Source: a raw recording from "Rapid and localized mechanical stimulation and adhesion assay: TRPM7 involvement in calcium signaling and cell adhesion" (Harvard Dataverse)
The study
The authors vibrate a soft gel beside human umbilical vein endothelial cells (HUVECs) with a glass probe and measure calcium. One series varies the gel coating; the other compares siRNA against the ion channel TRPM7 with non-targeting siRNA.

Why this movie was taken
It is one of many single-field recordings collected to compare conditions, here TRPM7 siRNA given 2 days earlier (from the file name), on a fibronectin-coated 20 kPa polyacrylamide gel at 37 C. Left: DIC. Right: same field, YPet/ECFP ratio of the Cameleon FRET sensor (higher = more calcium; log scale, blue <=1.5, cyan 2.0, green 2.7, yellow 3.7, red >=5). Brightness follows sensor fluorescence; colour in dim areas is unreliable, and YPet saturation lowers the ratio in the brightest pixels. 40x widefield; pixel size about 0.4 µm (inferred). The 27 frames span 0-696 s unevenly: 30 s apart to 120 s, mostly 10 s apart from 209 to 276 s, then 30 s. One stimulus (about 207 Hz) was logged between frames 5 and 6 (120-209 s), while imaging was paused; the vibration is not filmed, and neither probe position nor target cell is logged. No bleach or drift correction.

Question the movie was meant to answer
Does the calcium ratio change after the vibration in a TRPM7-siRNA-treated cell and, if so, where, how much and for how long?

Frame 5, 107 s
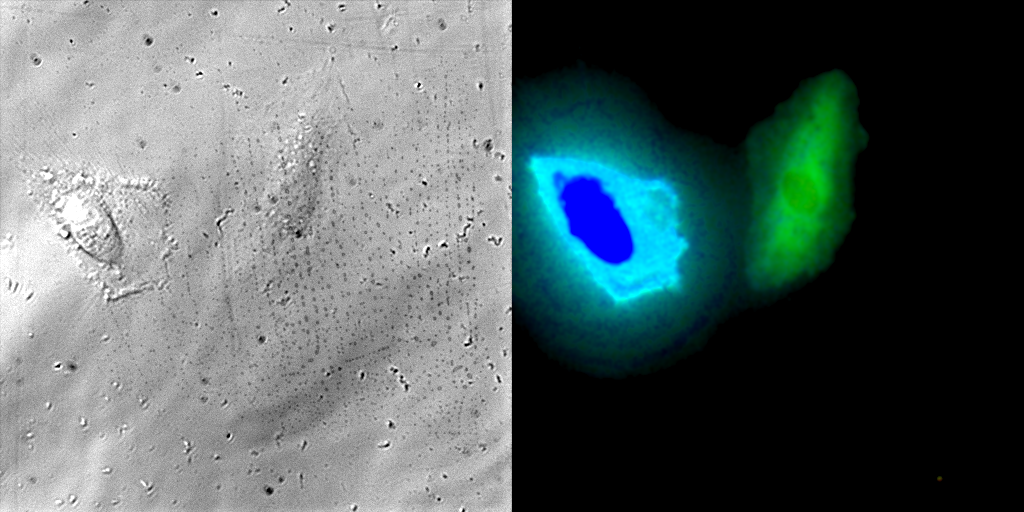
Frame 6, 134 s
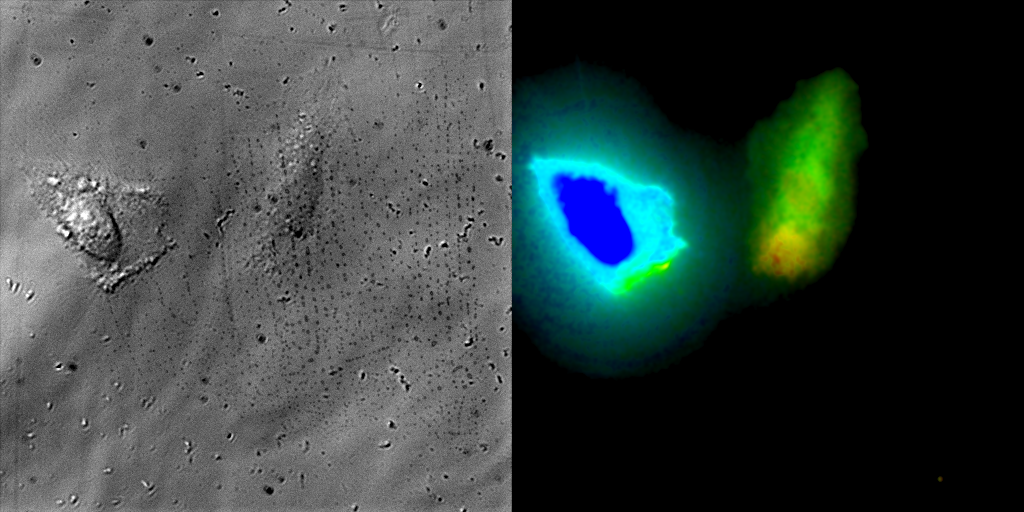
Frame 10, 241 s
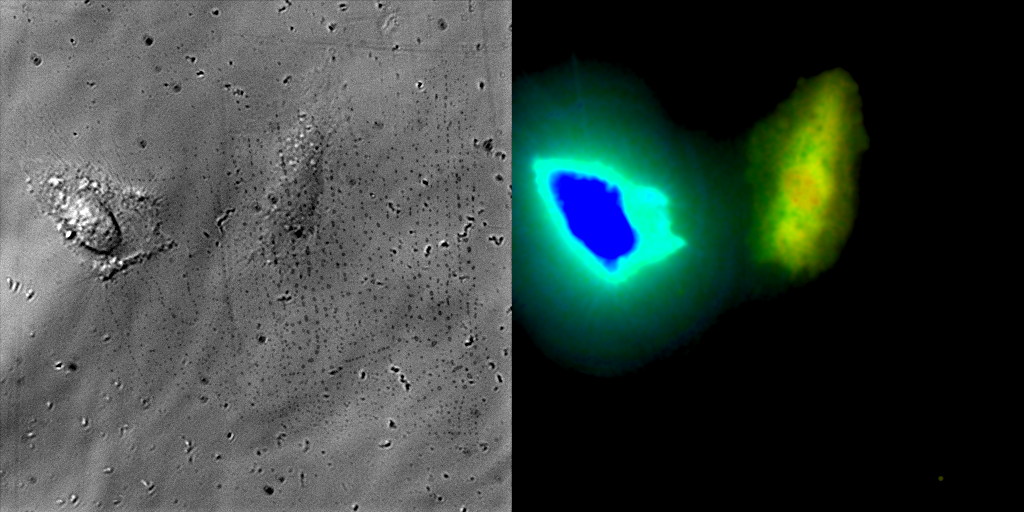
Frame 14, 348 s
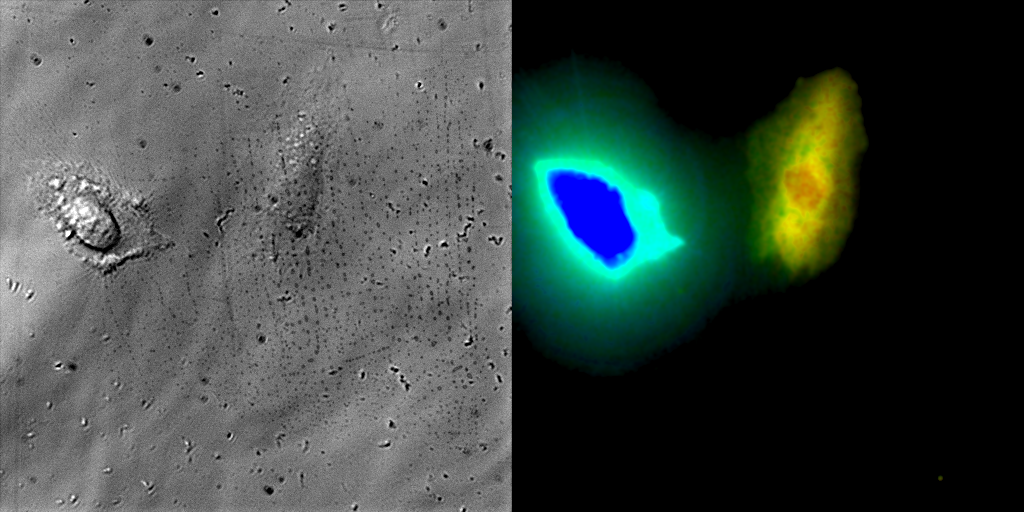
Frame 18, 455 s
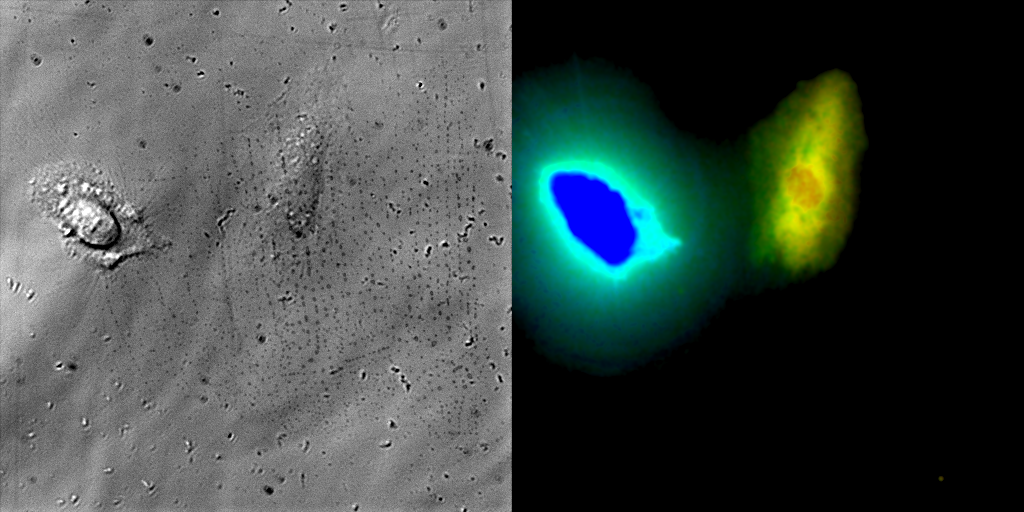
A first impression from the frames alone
Two-part calcium response: a local excess that fades within seconds, then a slow whole-cell climb in which the disturbed end rises again. Seen: the lower end is highest in the first post-stimulus frame (about 3.8) and falls to about 3.3 while the nucleus and upper half rise. The whole cell then climbs together to about 3.7-3.8 by frame 15 (336 s by the log). The lower end's second rise cannot come from its own earlier excess spreading out. Established: stores emptied by release can trigger store-operated entry, and endothelial TRP channels can feed slow global rises. Inference: a brief mechanical entry or small tear handed over to a second supply that outlasted the stimulus by minutes. The two control-siRNA cells I compared showed only a short local rise or a small late one. A slow climb may therefore be unusual, or may be cell-to-cell variation, a spontaneous event or slow leakage.

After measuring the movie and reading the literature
Local calcium jump, then a minutes-long whole-cell rise
In one of seven blood-vessel cells examined, vibrating the gel was followed by a calcium jump at one end that evened out within about half a minute, while calcium in the whole cell kept climbing for two minutes and took about four more to return to baseline.

The pattern is real but was seen once: in 1 of 7 cells and 1 of 9 cell-stimulus events. The tests that would name its cause (calcium-free medium, blockers, an impermeant dye, filming through the vibration) cannot be run on these movies, so mechanism is untested.

What is seen: in the first frame after the unfilmed vibration (209 s) the lower end of the right cell is at a ratio of 3.71, up from 2.55, with the upper-middle at 2.92. By 226 s they are 3.33 and 3.26. The whole cell then climbs from 3.28 to 3.70 at 336 s and is back at baseline by 576 s.

Could processing have made this? The movie is a smoothed, background-subtracted widefield projection, and ratio was read back from colour. The dip and second rise survive moved boxes (median drop 0.29, rise 0.28), a box tracking the retracting margin, and glare subtraction (3.95, 3.48, 3.79). Reconstructed YPet and ECFP move oppositely in bright and dim regions, but raw channels were unavailable. An artefact is unlikely. Widefield depth-averaging could still hide where the calcium enters.

What limits it: the second rise at the hot end is small beside the first jump. The local excess fades over about 17-37 s. A fast-plus-slow fit of the upper half beats one exponential by only 6 AICc units on 10 points, and the slow part may already be running when imaging resumes, so "hand-over" is not shown. A climb everywhere after the gradient has gone needs more supply or less removal; these cannot be told apart.

A local first rise is common (7 of 9 events), so the slow climb is not its usual sequel here. One siRNA recording has a noisy late rise in its hot block without a far climb, and one control has a delayed whole-cell rise without a local start. With 0 of 3 other siRNA cells and 2 controls, nothing supports a TRPM7 effect. The left neighbour has a local peak and plateau, so a shared cue is a live rival, although that cell is largely saturated.

The source paper reports mostly local transients and measures only the maximum near the probe. The nearest paper, PMC3203865, found that 80% of vibrated HUVECs respond globally, through stretch-activated entry, PLC/IP3 and store release. What is left as new is only this slow time course in one cell: a real, mostly expected result.

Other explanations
1. Shared field cue such as ATP from the stressed neighbour, or a medium or probe change (about 18%, may add to the main one). For: the left cell, already retracting before the stimulus, has a local peak (1.96 to 2.47) and plateau, and its far blocks rise 2.01 to 2.12 by +97 s; glare on its far side peaks at 266-276 s. Against: that cell is largely saturated, dim-area colour is unreliable, and no clear 336 s peak is seen. ATP itself is untested.
2. Small membrane tear with slow resealing (about 15%). For: local start at the end that then retracts about 13 px, slow recovery. Against: late rise is greater in the upper cell and nucleus than at the lower end, although part of the upper rise is equalisation; full return to baseline. No dye test, so not excluded.
3. Spontaneous event or cell-to-cell variation (about 5%). For: pattern seen once; one control cell has a delayed global rise with no local start. Against: climb begins as imaging resumes.
4. Imaging or processing artefact (about 2%). See artefact checks.
5. TRPM7-siRNA-specific effect: not supported. 0 of 3 other siRNA cells show it, and only 2 control cells were seen.

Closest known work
NEAREST, opened: PMC3203865, same group, HUVEC, Cameleon, vibrated gel. Same: global (80%) versus local (20%) responses; entry through stretch-activated channels, then PLC/IP3 and ER release. Different: horizontal vibration near 140 Hz, no siRNA; the text read does not describe a local excess that falls and then rises again over minutes. Left as new: only that time course, in one cell.
PMC8998223 (opened): Yoda1 on endometrial stem cells gives a fast and a delayed component, with store-operated entry contributing. Different: chemical agonist, cell type, not local.
PMC3531288 (opened, excerpts): mechanically started calcium waves along endothelial chains; bears on the neighbour rival.
PMC6692577 (not opened, abstract): TRPV4 local influx amplified by IP3-receptor release; agonist.
PMC7253181 (not opened, abstract): global IP3 signals from two modes of release.
PMC4422584: source paper, opened.

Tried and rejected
- Lower-end dip as retraction or glare artefact: rejected with margin tracking and glare subtraction.
- Spreading of one early load only: rejected, whole-cell ratio climbs 3.28 to 3.70 after the gradient has mostly gone.
- Single-exponential upper rise: fits worse (AICc -48.8 against -54.8), modest evidence on 10 points.
- Repeat across movies by automatic hottest block: 1 of 9 events; the same measurement does find the local first rise in 7 of 9.
- TRPM7-specific slow climb: not repeated in 3 other siRNA cells.
- Lower end's deficit at 336 s as biology: largely glare.
- Background offset or thickness alone: brightness up while reconstructed ECFP falls in bright and dim regions and then recovers; rejected as sole cause.
- Seven literature searches: nothing closer than the 2011 paper.

